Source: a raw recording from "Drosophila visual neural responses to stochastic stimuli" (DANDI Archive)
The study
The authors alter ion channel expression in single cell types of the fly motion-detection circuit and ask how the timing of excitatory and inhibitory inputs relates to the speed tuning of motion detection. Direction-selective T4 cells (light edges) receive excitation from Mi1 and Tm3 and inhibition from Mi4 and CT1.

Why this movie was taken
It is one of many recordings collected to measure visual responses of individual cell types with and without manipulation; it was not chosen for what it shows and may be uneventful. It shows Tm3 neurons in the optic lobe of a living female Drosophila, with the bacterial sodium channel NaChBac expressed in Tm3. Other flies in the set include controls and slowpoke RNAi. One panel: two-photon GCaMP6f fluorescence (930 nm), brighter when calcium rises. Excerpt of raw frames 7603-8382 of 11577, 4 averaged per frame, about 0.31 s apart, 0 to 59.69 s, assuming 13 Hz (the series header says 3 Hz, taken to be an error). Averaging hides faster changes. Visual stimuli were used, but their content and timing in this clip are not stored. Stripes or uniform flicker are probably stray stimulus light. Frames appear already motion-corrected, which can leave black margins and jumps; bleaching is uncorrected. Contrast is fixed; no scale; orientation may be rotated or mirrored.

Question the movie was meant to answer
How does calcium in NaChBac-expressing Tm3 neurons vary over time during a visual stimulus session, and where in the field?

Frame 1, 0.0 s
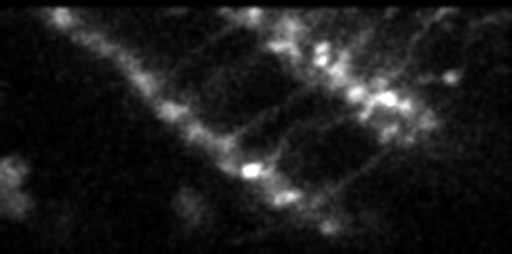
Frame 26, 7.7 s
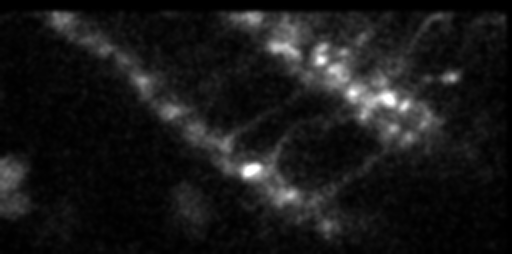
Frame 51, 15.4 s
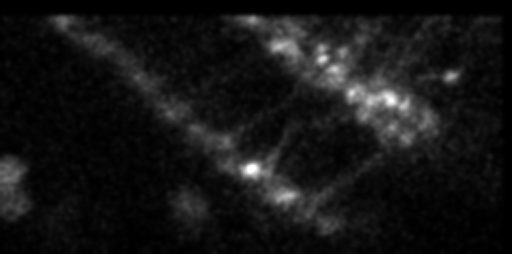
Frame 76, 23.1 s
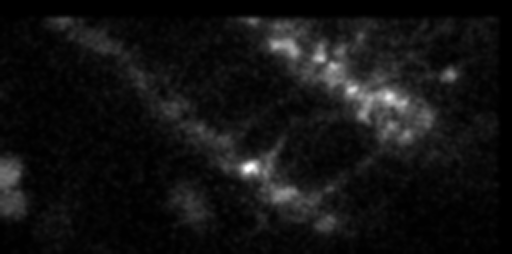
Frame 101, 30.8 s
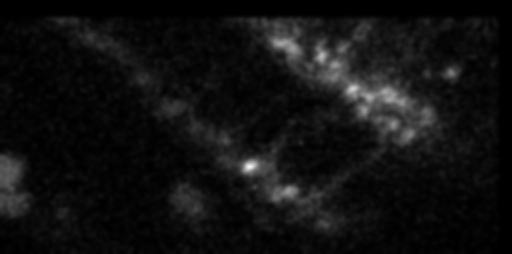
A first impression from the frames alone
Tm3 terminals lose most of their signal over tens of seconds, much more than the M5-like arbors. Seen in frames: the terminal layer falls smoothly to about 16% of its starting signal (time constant near 18 s in the notes), while M5-like arbors keep roughly half to two thirds. Established knowledge: GCaMP6f decays within about a second of calcium clearance, so a single ended response would fall faster. Inference: calcium had been held high mainly at the T4-facing outputs and drained slowly, for example as a NaChBac-supported plateau depolarisation faded, or as a large calcium or sodium load was pumped out and sodium-calcium exchange recovered. The depth of the fall resembles the active-to-quiet difference in a control fly of this set; only the slowness is unusual. Focus drift and bleaching are not fully excluded.

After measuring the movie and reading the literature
Slow glow loss in one moving, unresponsive fly
In one of three flies carrying an added sodium channel, the output ends of a motion-vision neuron lost most of their calcium-sensor glow over a minute while no visual flicker could be seen, but the tissue slid in step with the loss, so draining calcium is likely rather than shown.

What cannot be shown comes first: without a red marker, a z-stack, the neighbouring raw frames or the stimulus log, calcium and focus cannot be fully separated, and one measurement speaks strongly for focus. The tissue's total displacement follows the terminal signal with r -0.993, fast at first and nearly still after 40 s.

Tm3 neurons carry light-increment signals through the medulla to T4 cells. In this NaChBac fly the probable M9/M10 terminal layer, leading away from a bright swelling, falls to 0.16 of its start with a time constant of 18 s, while M5-like arbors end at 0.49. Six of 6 bright spots in this stretch end below 0.3, against 0 of 4 beyond it and 0 of 11 in M5. The first reader's numbers are right.

The meaning changes in two ways. The loss in absolute units is the same in both layers (427 and 442, r 0.99); M5 only keeps a larger component that does not fall. And the cells show no visual-like activity: detrended terminals vary by 2-5%, five other flies by 8-26%. Injected control responses at one fifth of real size would have been seen, at one tenth barely. Whether a stimulus was shown is unknown.

The decay occurs in 1 of 3 NaChBac flies and 0 of 3 others, so it is not a regular effect of the channel; a chance event in one fly is enough to explain it.

For calcium: three somata keep 0.78-0.99, the layer does not consistently broaden, its pattern persists through a six-fold fall (0.97; 0.91-0.92), and almost nothing new appears. The pattern test is partly helped by coarse layer shape and has no positive control. Against: the drift, the changed M5 pattern (0.82-0.86) and fading puncta and neurites. I put mainly-calcium at 60% and mainly-focus at 35%. One disturbance could have moved the tissue and raised calcium, which would fit drift, silence and decay together; this is inference. Bleaching is unlikely.

Averaging four frames cannot create the decay; the excerpt hides its onset.

The nearest opened papers are NaChBac in Kenyon cells, with reduced responses and plateau-like depolarisations longer than 100 ms, and anoxic depolarisation in the fly brain. Neither, as far as read, has a tens-of-seconds calcium drain in Tm3. The source paper could not be opened. This is a single-fly lead, worth checking only because the raw frames and stimulus log may exist.

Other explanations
1. Axial drift or tilt carrying the plane off the fast columns, about 35%. For: displacement and signal move together (r -0.993); spatial gradient; neurites fade; M5 pattern changes; large somata tolerate small axial moves. Against: fast-stretch pattern and width kept, almost nothing new enters. It does not explain missing visual responses. A disturbance could cause both drift and calcium change, so the correlation does not decide.
2. NaChBac plateau ending or sodium/calcium load being cleared (sub-case of calcium), about 12%. For: genotype. Against: 0 of 2 other NaChBac flies show it; no voltage.
3. Metabolic or spreading-depolarisation-like event, or failing preparation (sub-case), about 25%. For: silence, movement, high signal decaying. Against: no onset, no potassium or voltage record, somata hardly change.
4. Bleaching, below 5%: somata hold, brightest swelling slower than dim terminals, about 585 s into the session by file notes. A late laser change cannot be excluded.
5. Stimulus blank: may explain the silence, not the decay; background is inconclusive.
6. Ordinary end of a visual response, below 5%: too slow for GCaMP6f (established knowledge) and unlike five other flies.

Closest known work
PMC12487611 (opened in part), nearest: NaChBac in fly Kenyon cells reduces spiking and odour-evoked calcium; long (>100 ms) plateau-like depolarisations are cited. Same: channel, fly neurons, weak responses. Differs: cell type; no tens-of-seconds decline in the passages read. Left as new, if real: slow graded loss in Tm3 in one fly.
PMC3236231 (opened in part): anoxia or ouabain causes depolarisation and potassium surges in the fly brain, with two-phase recovery. Same: brain-wide ion upset and recovery. Differs: potassium and DC potential, imposed stress, no Tm3 calcium.
PMC8891015 (not opened): voltage in T4 and its inputs. PMC4749298 (not opened): calcium imaging in seizure-model flies. Topical resemblance only.

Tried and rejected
Bleaching as main cause. Broadening by defocus: none consistent. New structures entering: one patch, at a soma. Terminal-specific loss in absolute units: rejected. Stray light as stimulus marker: inconclusive. Visual responses: none above about 10-20% of control relative size. My earlier argument that dimming went on after drift had stopped is withdrawn: drift also went on to about 40 s. Two fine-texture tests were inflated by layer shape; replaced by a check, which may still be partly so.
Excerpting and processing: 4-frame averaging cannot make a minute-long decay but hides fast signals; the excerpt hides onset and recovery; motion correction shows the drift and cannot correct depth; display gamma was undone and few pixels saturate (0.16% in frame 1), slightly understating the brightest losses.

